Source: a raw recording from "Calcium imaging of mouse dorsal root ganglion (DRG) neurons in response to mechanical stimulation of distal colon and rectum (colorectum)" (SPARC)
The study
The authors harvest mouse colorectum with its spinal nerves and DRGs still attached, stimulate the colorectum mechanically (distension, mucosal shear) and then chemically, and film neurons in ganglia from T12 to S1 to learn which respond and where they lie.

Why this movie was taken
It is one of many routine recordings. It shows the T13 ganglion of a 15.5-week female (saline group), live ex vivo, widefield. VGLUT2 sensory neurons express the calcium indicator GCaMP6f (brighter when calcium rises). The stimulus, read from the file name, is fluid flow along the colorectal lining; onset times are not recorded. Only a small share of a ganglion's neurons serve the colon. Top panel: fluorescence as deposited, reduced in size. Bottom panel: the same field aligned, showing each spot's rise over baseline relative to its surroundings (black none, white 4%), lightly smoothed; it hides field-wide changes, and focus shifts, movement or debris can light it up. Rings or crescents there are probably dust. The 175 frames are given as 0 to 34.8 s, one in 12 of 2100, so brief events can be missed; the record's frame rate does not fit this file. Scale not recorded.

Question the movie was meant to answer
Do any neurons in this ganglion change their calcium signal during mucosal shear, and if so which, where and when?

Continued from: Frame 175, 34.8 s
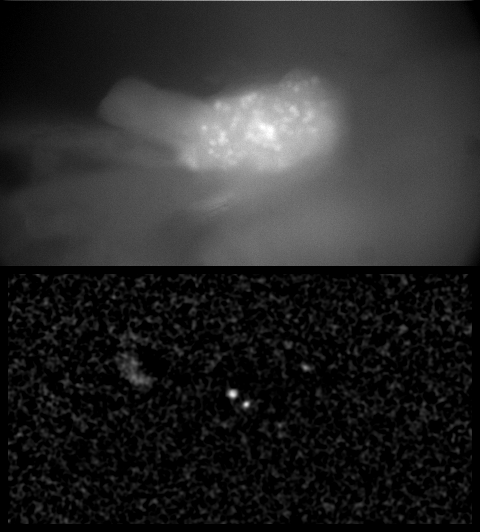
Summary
T13 sensory neurons carry signals from peripheral endings toward the spinal cord. Spikes that reach the soma open voltage-gated calcium channels, so GCaMP6f brightens with firing and dims as calcium is cleared. Most somata stayed at rest. A first neuron, in the cluster toward the nerve end, was already raised by almost 5% at 0 s, fell to about a quarter of that by 11 s and reached rest only after about 20 s. The second, beside it, made a small rise from 5.6 s to about 9 s, then a large one from 15.0 to 16.0 s, and stayed about 7% up to 34.8 s, probably through repeated spiking. The fourth rose from 20.0 s and stayed raised, waxing and waning. The fifth peaked near 23.2 and 25.0 s. The third, away from the nerve, burst six times, near 6.2, 10.0, 14.6, 20.4, 25.6 and 33.4 s. A sixth, near an edge, and a small soma near the opposite edge also flashed repeatedly, and a far neuron was sustained from about 32 s. The ganglion moved too little to produce these signals.

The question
Partly. Several neurons do change their calcium, most strongly neighbours in the cluster toward the nerve end: the second (15.0 s to the end), the fourth (20.0 s to the end) and the fifth (22.4 to 25.8 s). The frames at 15.2, 24.8 and 34.8 s show the second rising, three neighbours active together, and two still raised. The third neuron and other scattered cells fire repeatedly. The movie does not show that shear caused any of this. The ganglion is nudged at 5.0 s, possibly flow starting, and only small changes follow within about a second; the large rises come 10 s or more later. The first, second, fourth and fifth neurons show no such responses in two other shear recordings of the same ganglion, while several scattered cells are also active during distension. Spontaneous firing is at least as likely. Mucosal afferents are also rare in the splanchnic supply, about 4% of mechanosensitive fibres (PMC6288476).

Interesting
1. The second, fourth and fifth neurons lie in a row and make their large rises in order, about 5 s and then 2 s apart. This could be cross-excitation between somata, perhaps through satellite glia or released ATP, or chance among independently firing cells. In naïve mice, satellite glia do not respond in step with neuronal firing (PMC11024818), which weakens the glial route. Confidence in the order is high; in spread, low. Repeat trials, then block gap junctions or purinergic receptors, or silence the second neuron.

2. The second neuron holds a plateau for over 18 s while the fifth bursts and clears within about 1 to 2 s. They may be slowly and rapidly adapting afferents, or differ in calcium handling. Confidence in the difference is high; in its cause, low. Record spikes from each during timed shear, and compare clearance after matched nerve stimulation.

3. The third neuron bursts every 4 to 8 s here and also fires in the distension and other shear recordings, so it probably has ongoing activity unrelated to flow. It may arise in the endings, the cut nerves or the soma. Confidence in the repetition is high; in its origin, low. Record a long baseline without flow and block conduction between colon and ganglion.

